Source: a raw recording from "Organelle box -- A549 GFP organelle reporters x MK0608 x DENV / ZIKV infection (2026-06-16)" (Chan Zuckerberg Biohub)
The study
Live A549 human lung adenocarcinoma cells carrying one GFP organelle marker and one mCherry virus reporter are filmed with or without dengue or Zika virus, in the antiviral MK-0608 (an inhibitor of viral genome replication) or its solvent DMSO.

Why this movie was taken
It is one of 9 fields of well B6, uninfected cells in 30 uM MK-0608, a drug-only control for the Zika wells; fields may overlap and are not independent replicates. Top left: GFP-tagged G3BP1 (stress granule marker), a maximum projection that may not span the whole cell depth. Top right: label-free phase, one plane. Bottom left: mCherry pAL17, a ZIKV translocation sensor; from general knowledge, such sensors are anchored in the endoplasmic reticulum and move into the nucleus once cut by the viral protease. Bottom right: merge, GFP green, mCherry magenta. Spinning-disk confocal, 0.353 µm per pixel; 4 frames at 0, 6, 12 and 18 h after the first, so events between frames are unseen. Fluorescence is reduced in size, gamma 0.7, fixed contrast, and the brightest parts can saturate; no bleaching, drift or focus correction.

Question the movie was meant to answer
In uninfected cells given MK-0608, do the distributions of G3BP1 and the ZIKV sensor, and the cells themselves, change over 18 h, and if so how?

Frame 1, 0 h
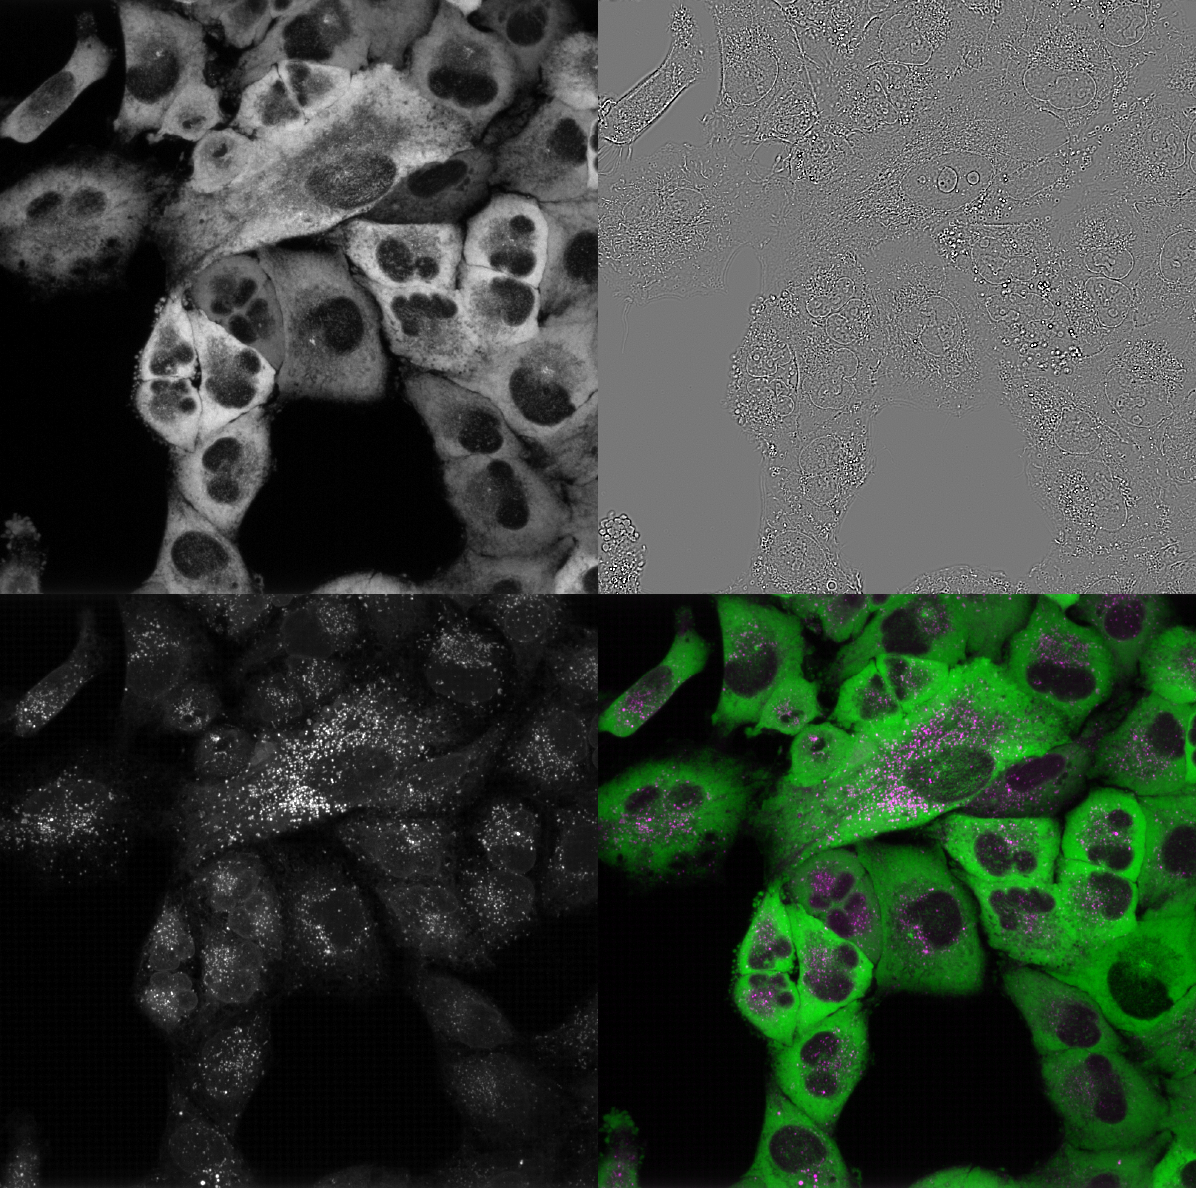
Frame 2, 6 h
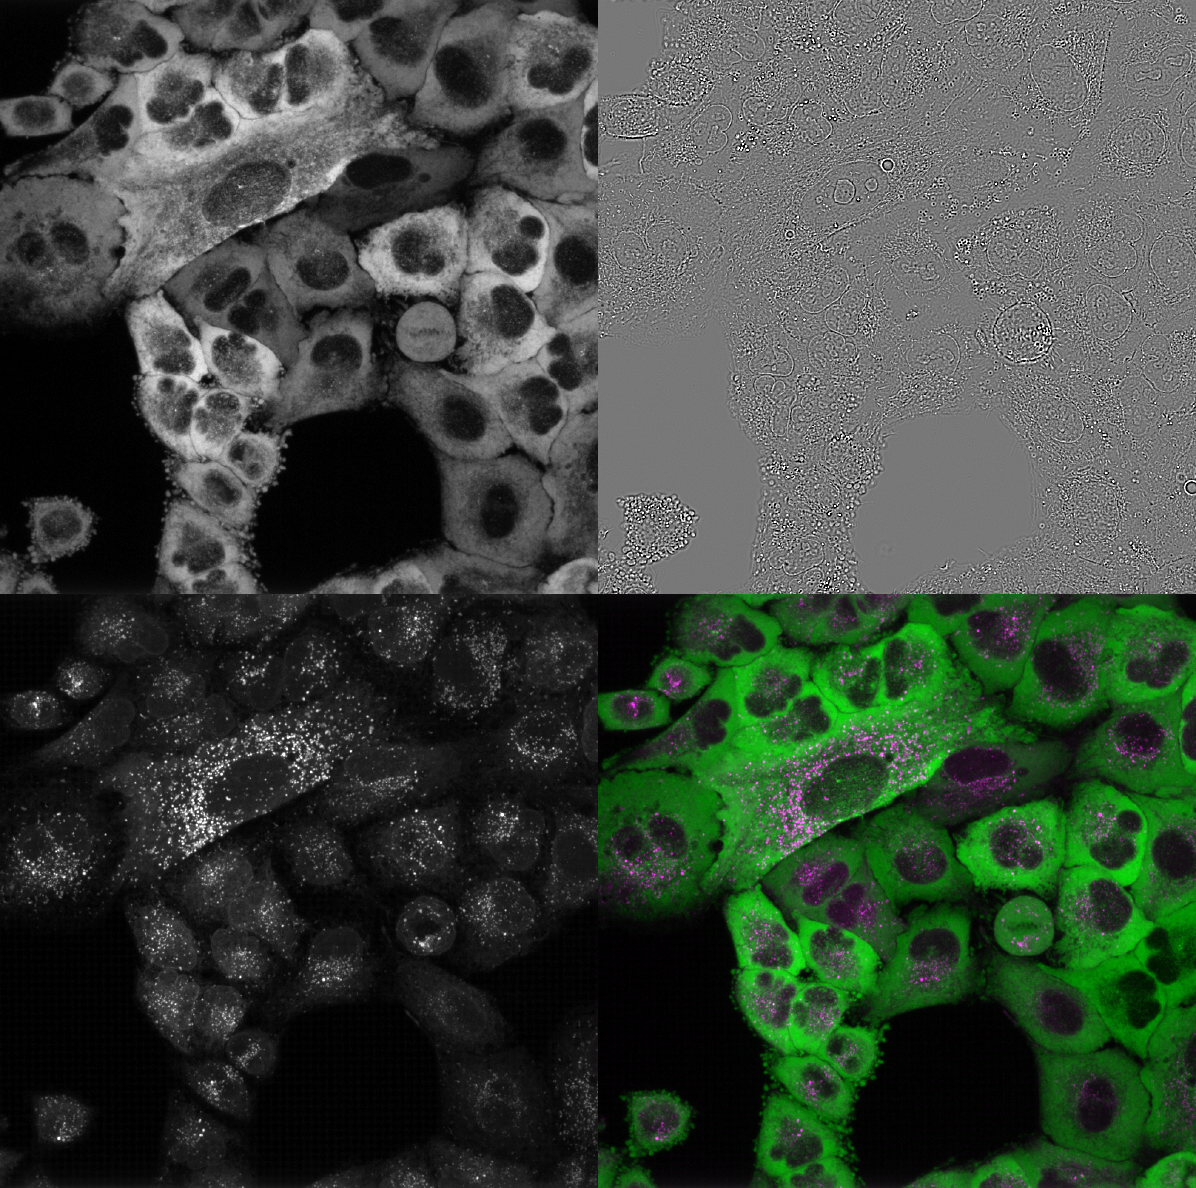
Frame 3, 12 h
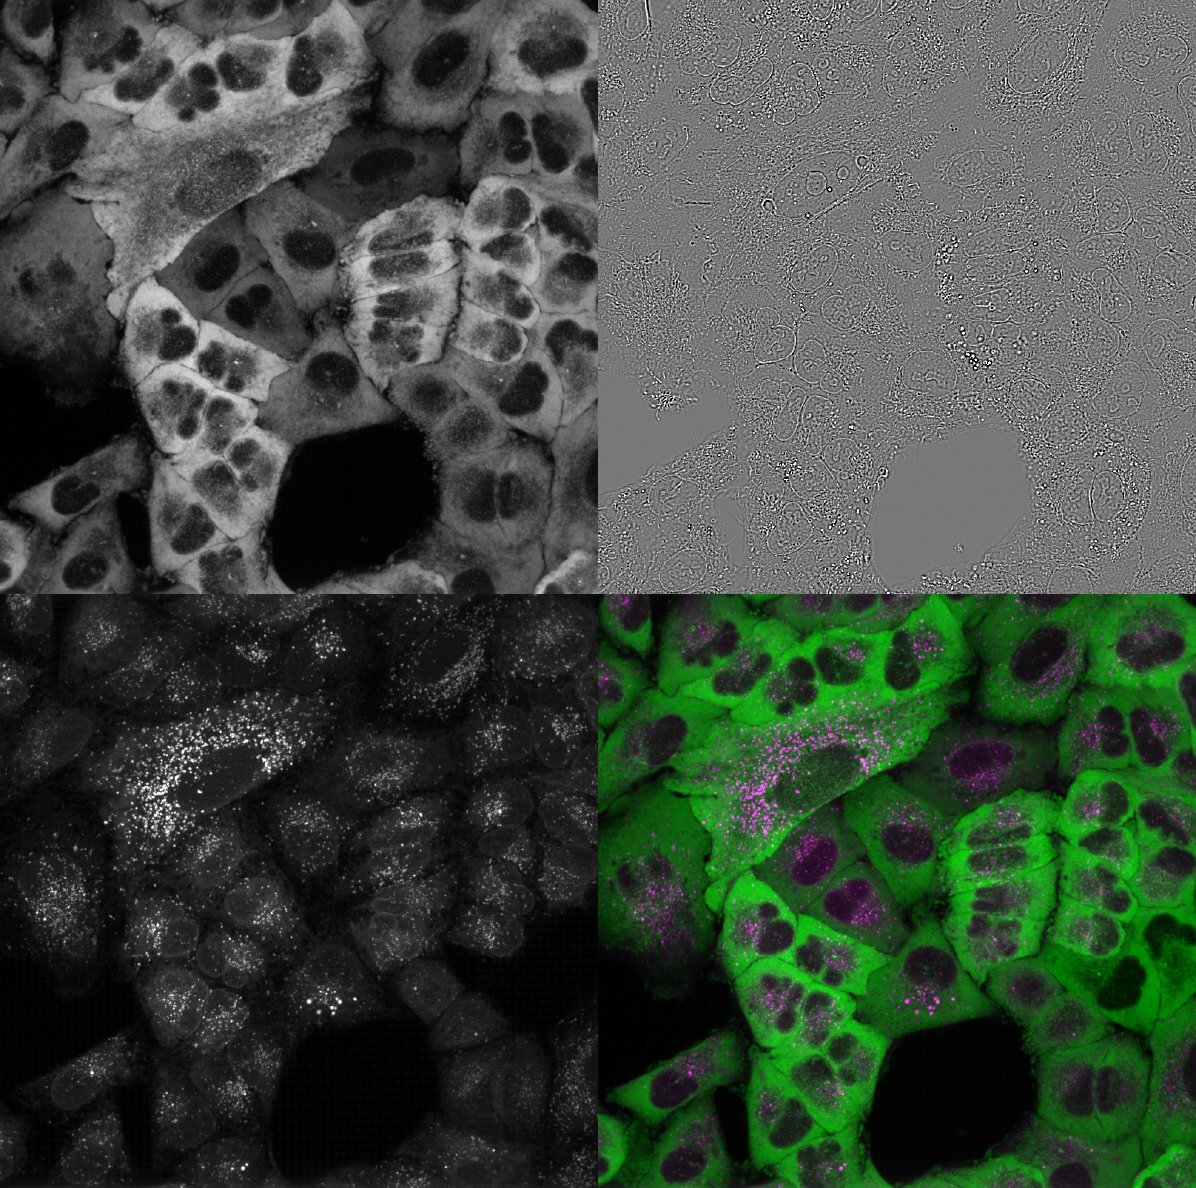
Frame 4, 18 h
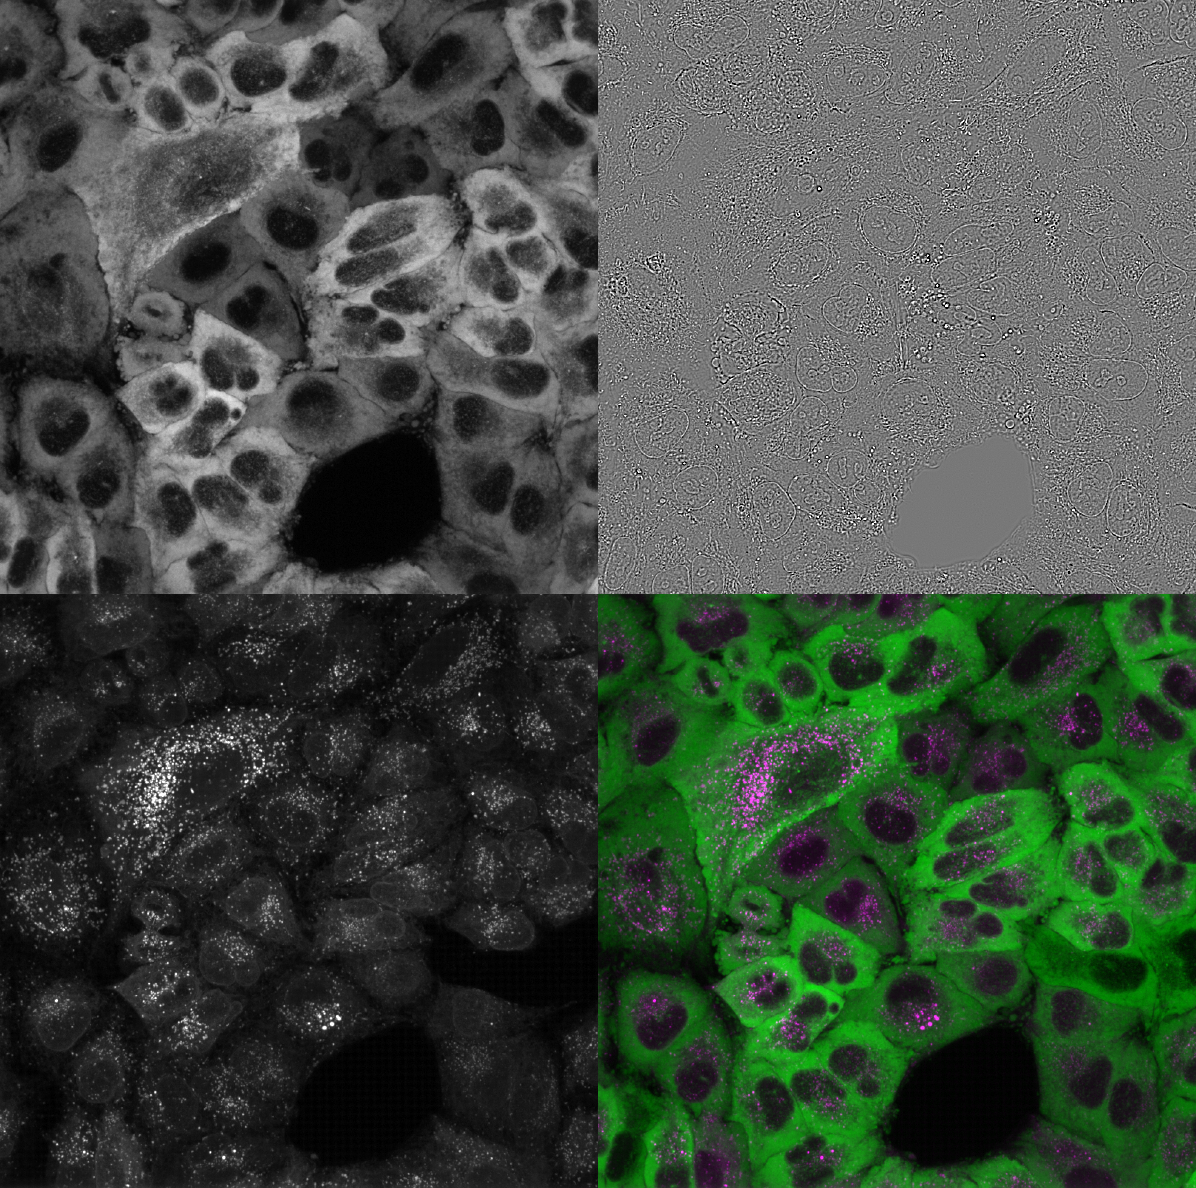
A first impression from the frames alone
Nuclear lobing may be a reversible phase after mitosis, not a fixed defect. At 0 h the dim cell (or sister pair) under the large cell shows several separate G3BP1-excluding lobes. At 6 h the same place holds more compact lobed nuclei. By 12 and 18 h it holds two dim cells, one with a smooth oval nucleus and the other still indented or bilobed. The flank cell goes the other way: its oval nucleus at 0-12 h is replaced by two lobed nuclei at 18 h. Inference: nuclei may re-form as lobes or micronucleus-like parts at mitotic exit and coalesce over several hours, so shape would report time since division. The notes explain how lobing arises but not how it is lost.

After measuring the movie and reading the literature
A few lobed nuclei smooth out between divisions
Of nine hand-picked lobed nuclei followed for 12 to 18 hours in cultured lung cancer cells, three became smooth ovals, three became less notched, and three stayed lobed or could not be scored, so lobing can fade but does not tell how long ago a cell divided.

What cannot be tested comes first. There is no DNA label, no z-stack and a 6 h gap between frames, so neither time since anaphase nor fusion of nuclear parts can be measured. Nuclei are seen as holes in G3BP1-GFP. A population test failed its visual check; for the record, it showed no net smoothing.

The target observation is partly right. At 0 h the dim area under the large cell holds two nuclei, probably sisters, each lobed round its own cluster of reporter puncta. Over 18 h both enlarge and become less indented: solidity 0.80 to 0.95 in the upper nucleus and 0.72 to 0.85 in the lower, which keeps a notch. Whether the lobes were separate is open. GFP pieces join at a looser threshold, but the mCherry signal has a line between lobes at 0 h, as a second envelope or a deep fold would give. The flank cell is best read as an unseen division between 12 and 18 h, after which two cells with lobed or multi-part nuclei stand in its place.

I measured 14 hand-picked nuclei in at least two frames, unblinded. Nine were lobed, notched or in two parts when first measured. Three of nine ended as smooth ovals: the upper target and two B6_7 daughters of a cell rounded at 0 h. Three became shallower but stayed indented. Three stayed lobed or could not be scored. Of seven followed daughters of cells seen rounded or in mitosis, four were lobed at first sight and two of those ended smooth; the other three were not clearly lobed, though a brief phase could be missed. One B6_2 daughter stayed lobed to 18 h. So lobing can fade in single nuclei, but shape does not report time since division.

Projection could contribute. GFP is a maximum projection, and cytoplasm over a dented or tilted nucleus looks like a cleft; the lower target's mCherry rim is rounder than its GFP lobes at 12-18 h. The upper nucleus is also oval in single-plane phase at 12 h, by eye, so projection probably does not explain everything. Gaps and hand choice of cells are further limits.

The cause is untested. My reading is that a small new nucleus is dented or folded round the centrosome-Golgi area and smooths as it grows. Lobed nuclei also occur in DMSO, so the drug is not required. The nearest paper opened shows blebs forming within 12 h of mitosis and either reabsorbing or persisting; lobulation at mitotic exit is also known. What remains new is a few whole-nucleus examples in A549.

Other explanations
1) Separate nuclear parts coalesce (first reader), about 20%. For: GFP pieces and the mCherry line between lobes at 0 h; A6_1 right nucleus goes from two dark parts at 0 h to one indented nucleus at 6 h, although it was then only just re-forming. Against: pieces join at a looser threshold; no fusion was filmed. Cannot be told from a deep fold opening.
2) Apparent change from projection, nuclear rotation or overlying cytoplasm, about 12%. For: GFP is a maximum projection, so cytoplasm above or below greys part of a nucleus; in the lower target nucleus at 12-18 h the mCherry rim is rounder than the GFP-dark lobes. Against: the single-plane phase image shows a large oval for the upper nucleus at 12 h, though phase was judged by eye and is unclear at 0 h.
3) A lasting clone or cell-state trait, about 10% as the main cause: bright cells stay lobed.
4) MK-0608: lobed nuclei are common in DMSO too, so the drug is not required; rates were not compared.
5) Two overlapping cells with simple nuclei (the reader's refuting case): partly true. There were two cells, but each nucleus was itself lobed.

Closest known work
Nearest: PMC13761373 (passages read): NLS-GFP time-lapse in MEFs; nuclear blebs typically form within 12 h after mitosis, about half reabsorb in interphase and half last to mitosis; >75% persist in HT1080. Same: post-mitotic onset, mixed reversible and persistent fate. Differs: local blebs, not whole-nucleus lobes.
PMC4350100 (passages read): YB-1 knockdown in HeLa gives lobulated G1 nuclei through microtubules at mitotic exit. Differs: perturbation; no loss of lobes in the passages read.
PMC13327547 (passages read): progerin-driven lobulation appears after division. Differs: mutant lamin.
PMC10308086 (passages read): says nuclei are rounded just after mitosis; runs against a general lobed phase.
PMC11647624 (passages read): vimentin at nuclear concavities in MDA-MB-231, and in A549 with TGF-beta; no link to mitosis in the passages read.
PMC7290758 (passages read): compact Golgi round the centrosome in G1; supports the geometry only.
Left as new: three whole-nucleus lobed-to-oval examples in A549.

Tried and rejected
Two automatic segmentations counted gaps between cells as nuclei, bit pieces from smooth nuclei (a plain oval scored 0.69) or lost most nuclei. Their output, for the record, did not support net smoothing: lobed-to-smooth 35 against smooth-to-lobed 28, and 6 against 9; area against solidity rho 0.09 and 0.14. It is not used either way. First circle measurement mixed the sisters; replaced by hand-set ellipses, still contaminated in places. Changed on rechecking: I had called the mCherry outline of each target nucleus continuous at 0 h; a check shows a line between lobes. I had called the A6_1 young pair oval throughout; its right nucleus is in two dark parts at 0 h and indented later. A6_0 and A6_1 telophase families with uncertain links are not counted.

